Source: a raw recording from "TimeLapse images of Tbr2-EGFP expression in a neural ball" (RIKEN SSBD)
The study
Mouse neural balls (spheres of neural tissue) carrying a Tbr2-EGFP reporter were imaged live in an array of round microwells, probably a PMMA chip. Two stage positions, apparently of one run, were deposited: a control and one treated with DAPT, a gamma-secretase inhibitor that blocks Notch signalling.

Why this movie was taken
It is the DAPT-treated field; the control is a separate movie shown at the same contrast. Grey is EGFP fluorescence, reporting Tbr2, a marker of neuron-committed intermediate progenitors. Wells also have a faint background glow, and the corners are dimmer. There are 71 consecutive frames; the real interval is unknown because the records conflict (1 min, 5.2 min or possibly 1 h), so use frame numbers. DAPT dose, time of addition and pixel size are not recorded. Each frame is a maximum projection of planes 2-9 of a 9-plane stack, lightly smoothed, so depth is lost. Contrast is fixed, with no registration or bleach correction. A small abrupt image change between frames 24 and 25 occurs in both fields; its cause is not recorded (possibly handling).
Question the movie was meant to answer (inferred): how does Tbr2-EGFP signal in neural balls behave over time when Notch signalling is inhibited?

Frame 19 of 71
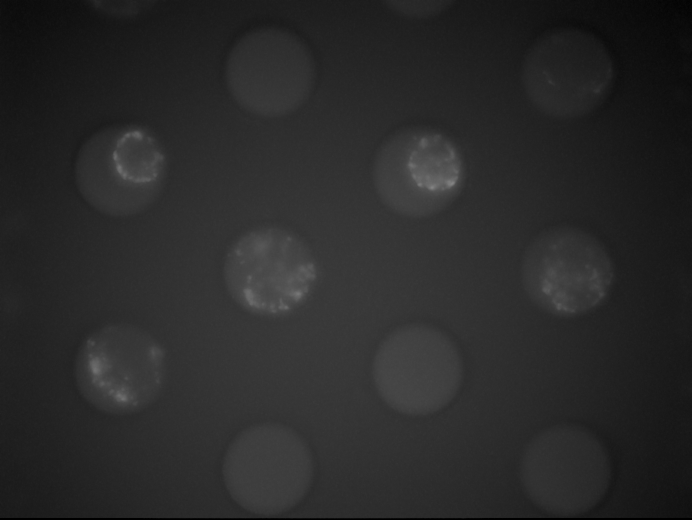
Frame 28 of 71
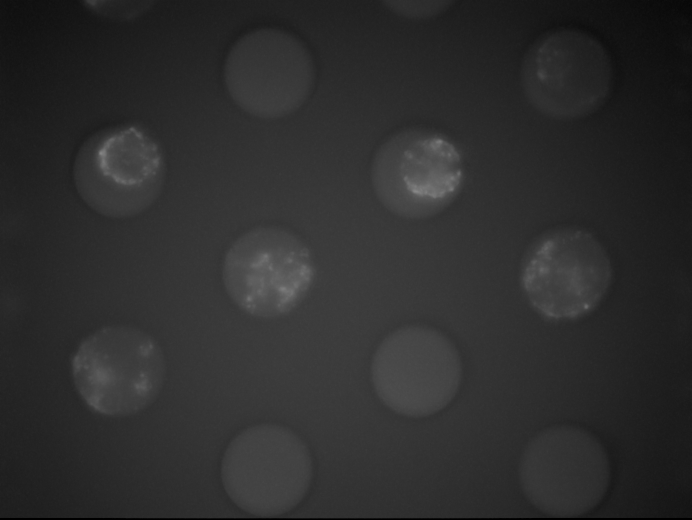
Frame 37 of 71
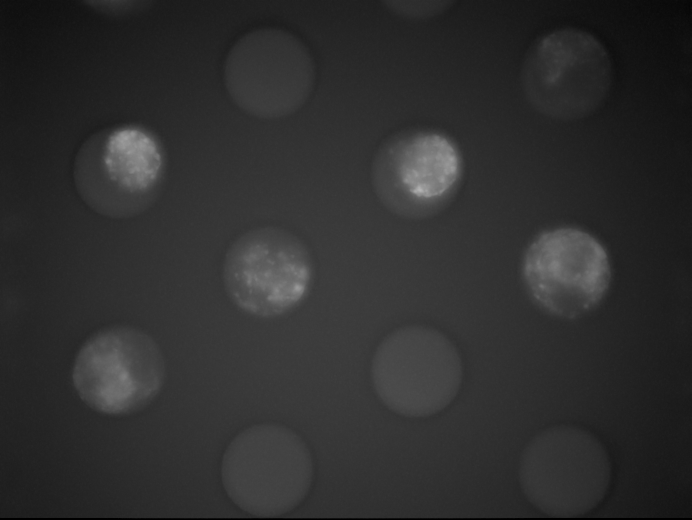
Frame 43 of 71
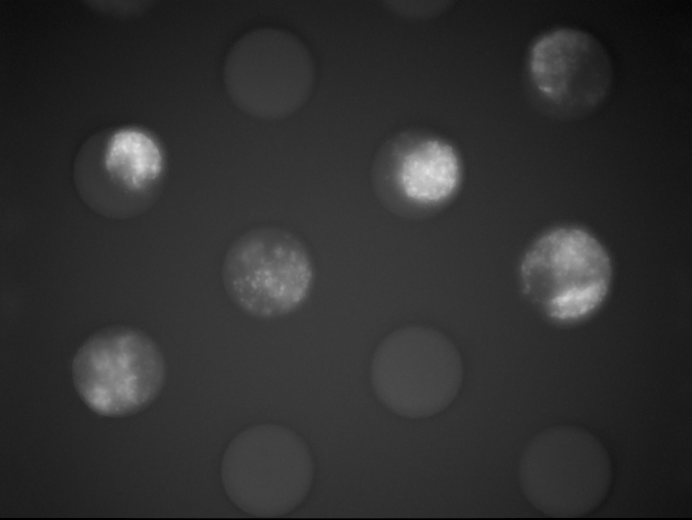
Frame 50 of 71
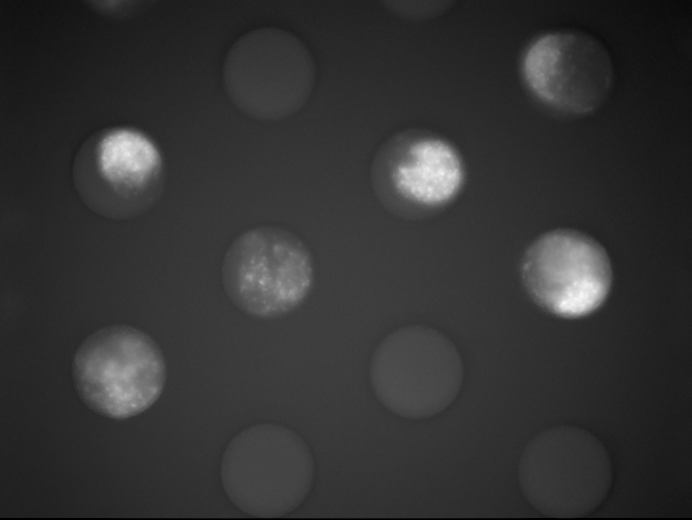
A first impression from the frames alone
The shared steep rise follows the frame 24-25 disturbance by a short lag. Seen: balls with different starting patterns brighten steeply within a narrow window, the left-hand compact ball by about frames 31-33, the other compact ball and two large balls by about 35-37, and the faint ball by about 37-39. Background: an abrupt image change between frames 24 and 25 occurs in both fields and the time of DAPT addition is unrecorded. Inference: if that handling was DAPT or vehicle addition, the earlier frames are a pre-drug baseline and the lag of roughly 6-14 frames is the time for Notch release, Tbr2 induction and EGFP maturation. This would change how the experiment is read. The coincidence could also be chance, since DAPT may have been present throughout.

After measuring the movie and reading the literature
Neural balls brighten together after apparent culture handling
All six wholly visible drug-treated neural balls began to brighten steeply within about four frames of each other, roughly nine frames after a disturbance that looks like handling of the culture, but the control had the same disturbance and a weaker one followed 24 frames later, so the movie cannot show that this was when the drug was added.

The test that would decide this claim, a record of when DAPT was added, could not be run. What the movie gives is timing.

Notch block should release progenitors into the Tbr2 state. In the one DAPT movie, 6 of 6 wholly visible balls turn sharply upward at frames 31.5-35.5, mean 33.25, although they differ in size, brightness and pattern. Median pixels give 31.75-33.25. The control has no field-wide rise, but 1 of its 4 balls rises modestly from frame 35 and another turns up slightly at 24. Two edge slivers in the DAPT field show no resolvable rise and cannot be judged.

The change at 24-25 is real and is in both fields. Empty wells gain 17% and 14% in contrast, and a weaker step follows at 48-49, again in both. The chip also moves by a fraction of a pixel at 24-25 in both fields. An injected 14% gain would have made steps of 2.4-5.8 counts in control balls; observed were -0.8 to 1.6, which excludes a full lamp gain, not a small partial one. Handling of the culture, probably medium replacement or top-up, is the best inference, daily if a frame is one hour. The fluid's fluorescence and the frame interval are untested. The record does not mention the second step.

This weakens the case for drug addition. The control received the same step, and it recurs. A random common onset falls within 11 frames after 24.5 with p=0.17, or after either step with p=0.35, using a window chosen after seeing the data. The lag also depends on the curve: a squared rise starts at 25-32.5, a cubic one at 19-29.5, sometimes before the step, and the squared rise fits better in 2 of 6 balls. Five of six balls were already drifting up beforehand. I give addition at 24-25 about 45%, DAPT from the start with a common delay 38%, and a refresh-triggered response 14%.

Could processing have made it? Maximum projection favours bright cells and loses depth, so rotation or rearrangement can alter amplitude and shift single onsets by frames. It could not readily raise median pixels in six balls together while empty wells stay flat. Well averaging mixes ball and empty fluid in compact balls, where the darkest pixels do not follow. Fixed contrast and 8-bit video hardly saturate. Slow focus drift is not excluded.

The nearest paper opened is PMC9481873: DAPT raises TBR2 and live neurogenic reporters in human cultures over days. Only the frame-level agreement of six mouse balls, in one run, is left as new. Frames 1-24 should not be assumed to be a pre-drug baseline.

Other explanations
1. DAPT present before frame 1, long common delay, 24-25 routine (about 38%). For: shared, recurring steps; steady upward drift before 24 in 5 of 6 balls. Against: about 33 frames of slow drift ending within 4 frames in six unlike balls needs a common clock, such as time since plating.
2. DAPT already present; a refresh or fresh nutrients trigger the rise (about 14%). For: control balls at 24.25 and 35.25 turn up. Against: the other 2 of 4 control balls slow or stop.
3. Optical artefact making the rise (<3%). Against: the rise comes 7-11 frames after the step, empty wells do not follow it, and a 14% gain injected into the four control balls would give steps of 5.2, 2.9, 5.8, 2.4 against observed -0.8, 1.2, 1.6, -0.2. A partial gain is not excluded: one of four reaches 40% of the injected value, although the fluid step itself may supply this. Rim sharpness is slightly higher in frames 25-34 than 15-24 in both fields (0.154 to 0.173; 0.192 to 0.219), without a distinct jump at 24-25, so slow focus drift is possible.
4. Six independent chance onsets: p=2.5e-6 for a span of 4 frames or less. The balls share one dish and history, so this does not show a drug cause.
5. Plateau caused by the 48-49 step: breaks at 46.5, 46.5, 47.5, 47.5, 48.5, 51.25; 4 of 6 precede it and one coincides, so not supported.

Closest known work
NEAREST: PMC9481873, opened at passages. Human iPSC neural cultures with live NGN2/TUBB3 reporters; DAPT from day 11 raised reporter-positive cells on days 14-17, with high TBR2 mRNA on days 13 and 15 and lower HES1. Same: a marked DAPT addition is followed by more TBR2 and brighter live neurogenic reporters. Differs: human, no Tbr2 reporter, day resolution. Left as new here: only the frame-level agreement of six mouse balls; the lag from the drug is not established.
PMC3553067, opened at passages: mouse enteric neurospheres, 96 h DAPT; Hes1 down 50%, Hes5 almost 90%, more Tuj1 cells. Differs: enteric, endpoint, no Tbr2.
PMC3149061, opened at passages: two days of DAPT induces Ascl1 in mouse Muller glia. Differs: retina, endpoint.
PMC8313239, opened at passages: Tbr2-GFP mouse cortex profiling; intermediate progenitors are the source of Delta to Notch in radial glia. No DAPT time course in the passages.
PMC3040755, opened at passages: Shh, Notch and Tbr2 in neocortex; no DAPT passage returned.
Transient Notch inactivation synchronising retinal progenitors is recalled only; a search did not return it.

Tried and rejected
Full lamp or exposure gain at 24-25 (injected-gain test; partial gain remains possible). A shift of fields large enough to matter (under about 1 px; but a small movement is present, a check, correcting an earlier reading of it as ordinary jitter). A long hidden gap: ball texture correlation across 24-25 is within the neighbouring range, though it is low throughout in the faint and right balls and so is a weak test. A common immediate response at 24.5: slopes change in mixed directions (UL 0.32 to 0.80, LL 0.16 to -0.08). A single exponential over frames 1-42, with the same number of parameters as the break, fits worse in 6 of 6 balls (rms 0.54-2.60 against 0.44-1.08); a squared rise fits better than the break in 2 of 6 (UR, TR) and worse in 4. Other brightness shifts (4-5, 15-16, 67-68) are nearly flat across the image, unlike 24-25 and 48-49, which scale with local brightness. An empty-well contrast drop of 0.56 and a 2 px movement at 1-2 in main only are further unexplained start-up changes. Two last searches were refused at the limit.

